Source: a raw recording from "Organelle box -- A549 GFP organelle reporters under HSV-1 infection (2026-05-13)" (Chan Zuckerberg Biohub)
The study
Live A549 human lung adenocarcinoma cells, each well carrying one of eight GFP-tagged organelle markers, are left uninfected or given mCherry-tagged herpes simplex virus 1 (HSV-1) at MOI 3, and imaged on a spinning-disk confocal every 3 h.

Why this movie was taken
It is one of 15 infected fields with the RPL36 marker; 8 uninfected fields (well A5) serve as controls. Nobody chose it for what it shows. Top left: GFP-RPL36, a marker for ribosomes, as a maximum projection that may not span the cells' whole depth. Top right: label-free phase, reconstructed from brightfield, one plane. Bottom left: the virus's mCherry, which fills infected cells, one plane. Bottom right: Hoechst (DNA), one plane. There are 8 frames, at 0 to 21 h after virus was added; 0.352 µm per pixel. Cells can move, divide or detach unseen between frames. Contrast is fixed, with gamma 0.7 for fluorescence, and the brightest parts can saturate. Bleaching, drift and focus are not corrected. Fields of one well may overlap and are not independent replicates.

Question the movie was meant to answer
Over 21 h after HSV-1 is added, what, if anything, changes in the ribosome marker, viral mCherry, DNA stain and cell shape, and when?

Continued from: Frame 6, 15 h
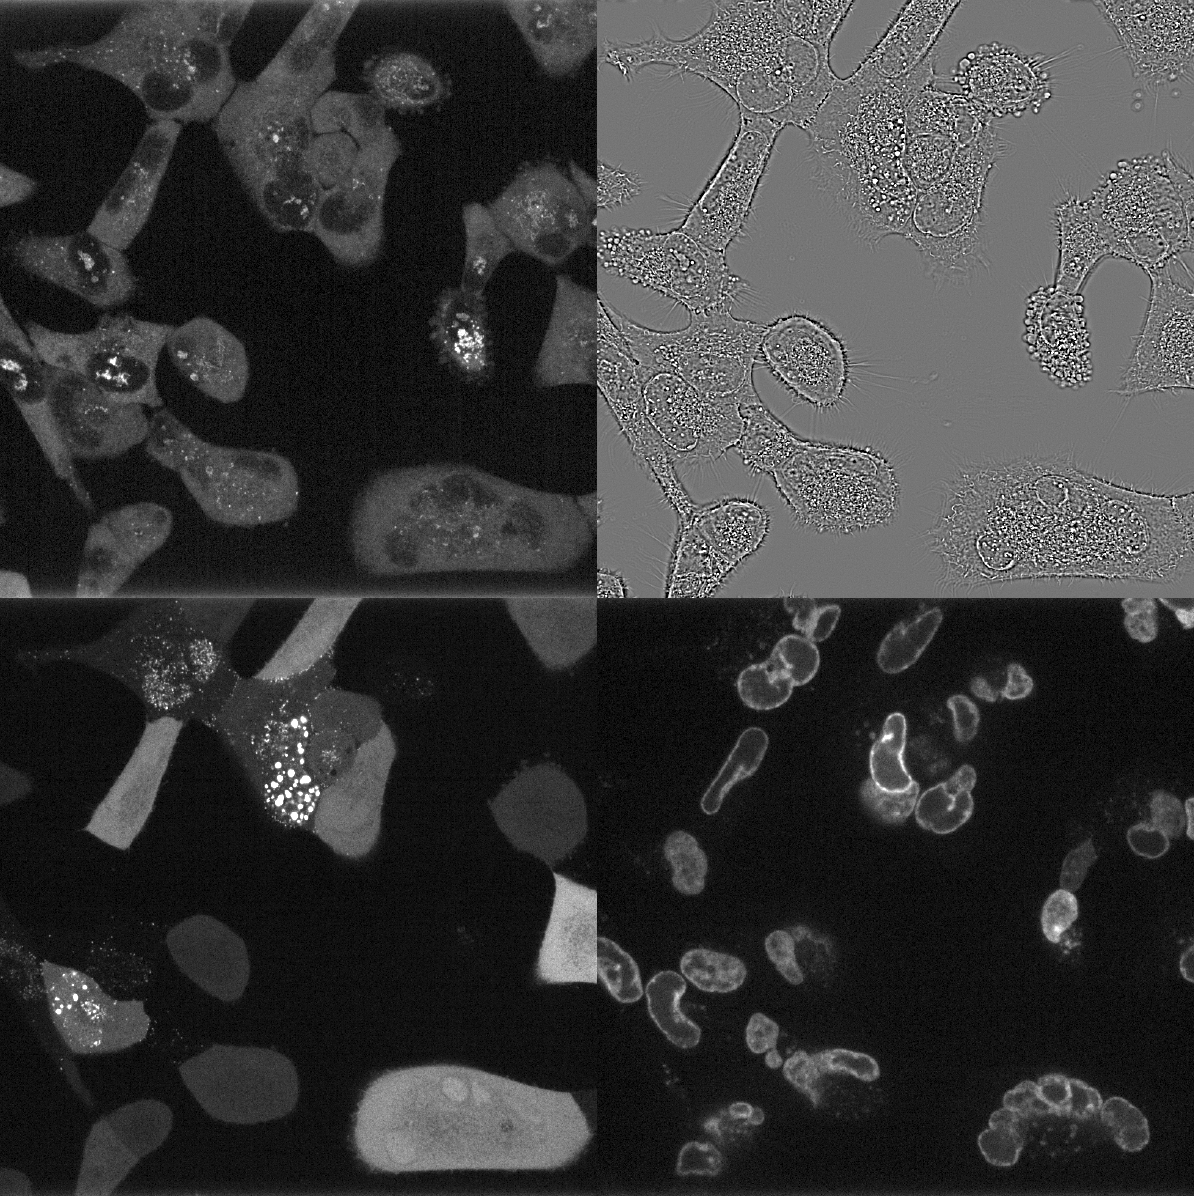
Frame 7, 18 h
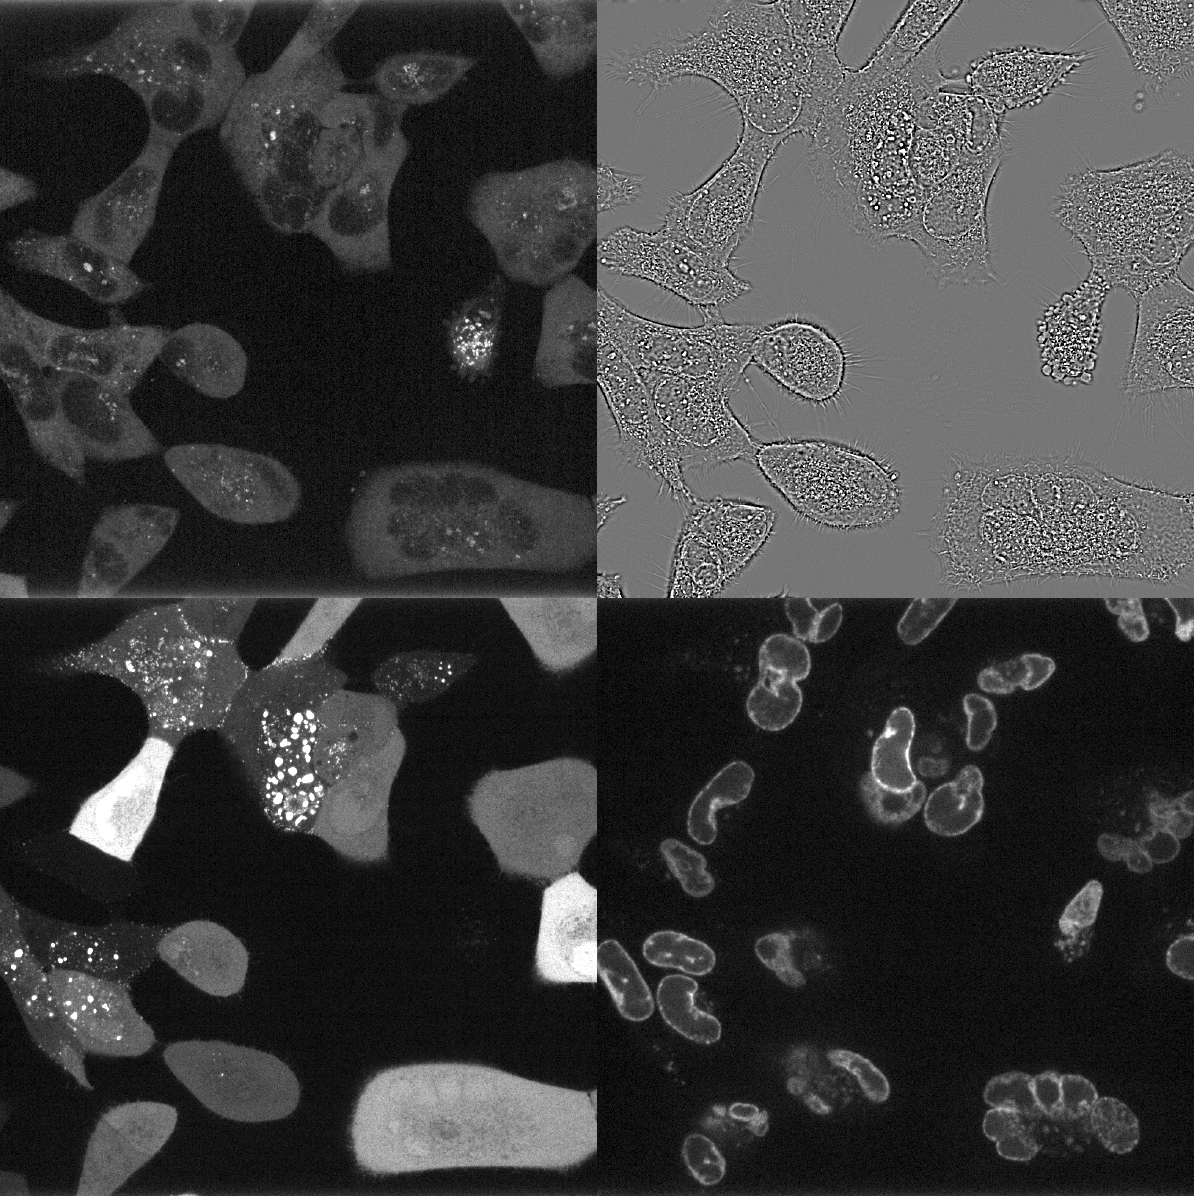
HSV-1 is now overtaking the cells that had held out. The left-hand cells lose most of their bright RPL36 nucleoli within 3 h, as their chromatin forms clearer rims and mCherry droplets appear over a faint fill. Just above them, a neighbour with barely detectable mCherry keeps a small nucleolar remnant, so the cells remain out of step. RPL36 still fills the cytoplasm even of the left bridging cell, whose mCherry has nearly saturated, so ribosome content has not collapsed there.

In the upper-left cell, mCherry puncta once gathered over the nucleus now spread through the cytoplasm and line its borders. Viral assemblies moving toward cell contacts would fit, but aggregates or vesicles are possible.

The upper-right cell has lost most of its blebs, re-spread and gained mCherry puncta, so its blebbing was not terminal. The puncta-filled cell still blebs without clear mCherry. The small cell beside it is no longer distinct, while the larger right-hand mass has spread over that side and now shows additional small, dim nuclei there under one even mCherry fill. Fusion into that mass is therefore more likely than detachment, though the cell's path was not seen.

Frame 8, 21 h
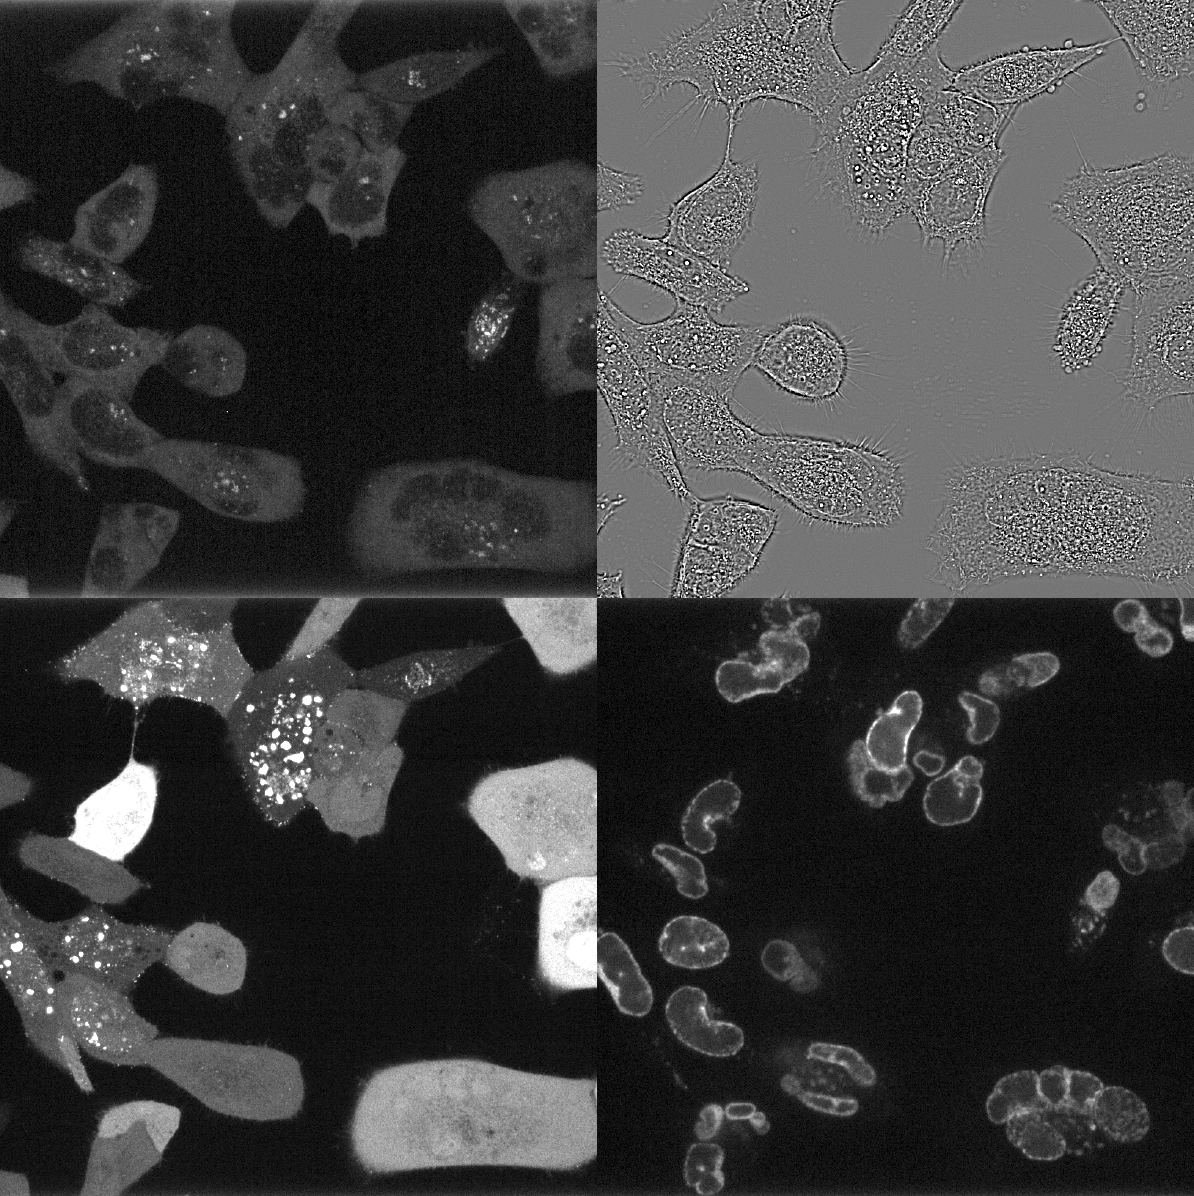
HSV-1 gene expression has now reached nearly every cell, and the last laggard on the left changes most: the cell below the bridging cell goes from barely detectable to clear, even mCherry and loses its bright nucleolar remnant, leaving small RPL36 spots. Diffuse mCherry also rises in its droplet-bearing neighbours and in the right-hand cells. Cytoplasmic RPL36 persists even where mCherry saturates, so ribosomes probably remain available, though translation is not measured.

Contacts are loosening unevenly. The bridging cell has retracted from the upper-left cell, leaving a thin mCherry-containing thread, while the upper-right and lower-middle cells extend toward neighbours. The lower-right syncytium keeps its arc of nuclei.

In the upper-left cell, puncta are again concentrated around the nucleus, with fewer at the borders, weakening my suggestion of steady outward transport. The puncta-filled cell is smaller again and still beaded along its edge, though its blebs are finer than at 18 h. It still lacks clear diffuse mCherry, so neither its fate nor a link to infection can be settled. No cell visibly lyses over this interval.

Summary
HSV-1 replicates in the nucleus but needs host ribosomes to make its proteins. At 0–6 h the A549 cells kept bright RPL36 nucleoli, cytoplasmic RPL36 and mostly textured interphase chromatin. They spread until 3 h, then began to contract by 6 h, before detectable diffuse mCherry. At 9 h mCherry first appeared, already alongside nuclei whose chromatin was pressed into a rim, probably by unlabelled viral replication compartments. By 12 h the lower-right cells formed a strongly mCherry-positive, probably fused mass, and compact nucleoli were breaking down there and in the upper-central cells. At 15–18 h mCherry spread through most cells, a second probable fusion formed on the right, and holdouts on the left lost their nucleoli. By 21 h nearly every cell was positive, with hollowed nuclei and small RPL36 remnants. Cytoplasmic RPL36 persisted; it dimmed by about 30% from 0 h, but two uninfected fields dimmed as much, so this shows no virus-specific loss. The existing ribosome pool therefore probably outlasts nucleolar organisation. The cells came to cover much less of the field, but no lysis was seen.

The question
The movie, read beside uninfected fields, answers most of it. Diffuse mCherry is absent through 6 h, appears at 9 h, rises strongly at 12–15 h and saturates in some cells by 18–21 h. Hoechst shows chromatin rims from 9 h, widespread by 15–21 h; two uninfected fields show none by the same measure. RPL36 nucleoli are largely intact at 6 h, distorted in some cells at 9 h and lost progressively from 12 to 21 h; they stay stable in uninfected cells. At 12 h the loss is in mCherry-positive cells, where nucleolar area is about a third of that in negative ones. Covered area falls from about 82% at 3 h to 46% at 21 h, whereas uninfected fields fill to over 90% and gain many nuclei; two other infected fields also contract from 6 h. Infection is thus the likely cause of rims, nucleolar loss and contraction. All fields come from one well per condition, so well effects remain possible, and 3 h sampling blurs the order.

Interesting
1. *Two mCherry forms.* Some cells fill evenly; others accumulate puncta, growing to large droplets, over a dimmer fill from 9 h. Most droplets lie over nuclei, except in the upper-left cell, where they also spread to the borders at 18 h. The difference is clear, its meaning uncertain. Aggregates of a tagged viral protein are possible, as reported for tagged VP26 [PMC3432071]; viral assemblies or, outside the nucleus, lysosomal reporter are others. Z-stacks with capsid and lysosome stains, and identification of the tagged protein, would test this.

2. *Nuclei and cell shape change before reporter rises.* Contraction starts by 6 h, and rimmed nuclei accompany barely detectable mCherry at 9 h, and in the left bridging cell at 12 h. Reporter may lag replication; I am moderately sure. Imaging every 15–30 min with an ICP8 or viral-DNA label, with and without a viral polymerase inhibitor, would establish the order.

3. *Selective fusion.* The lower-right mass shares mCherry and gathers its nuclei into an arc, and a right-hand mass replaces several separate cells at 15–18 h, while some touching cells, such as the lower-left pair at 21 h, keep sharp mCherry boundaries. Fusion is likely, but already multinucleated or overlapping cells could contribute. Mixing differently labelled cells, staining membranes and blocking gB or gD would test it; microtubule drugs would test nuclear gathering.

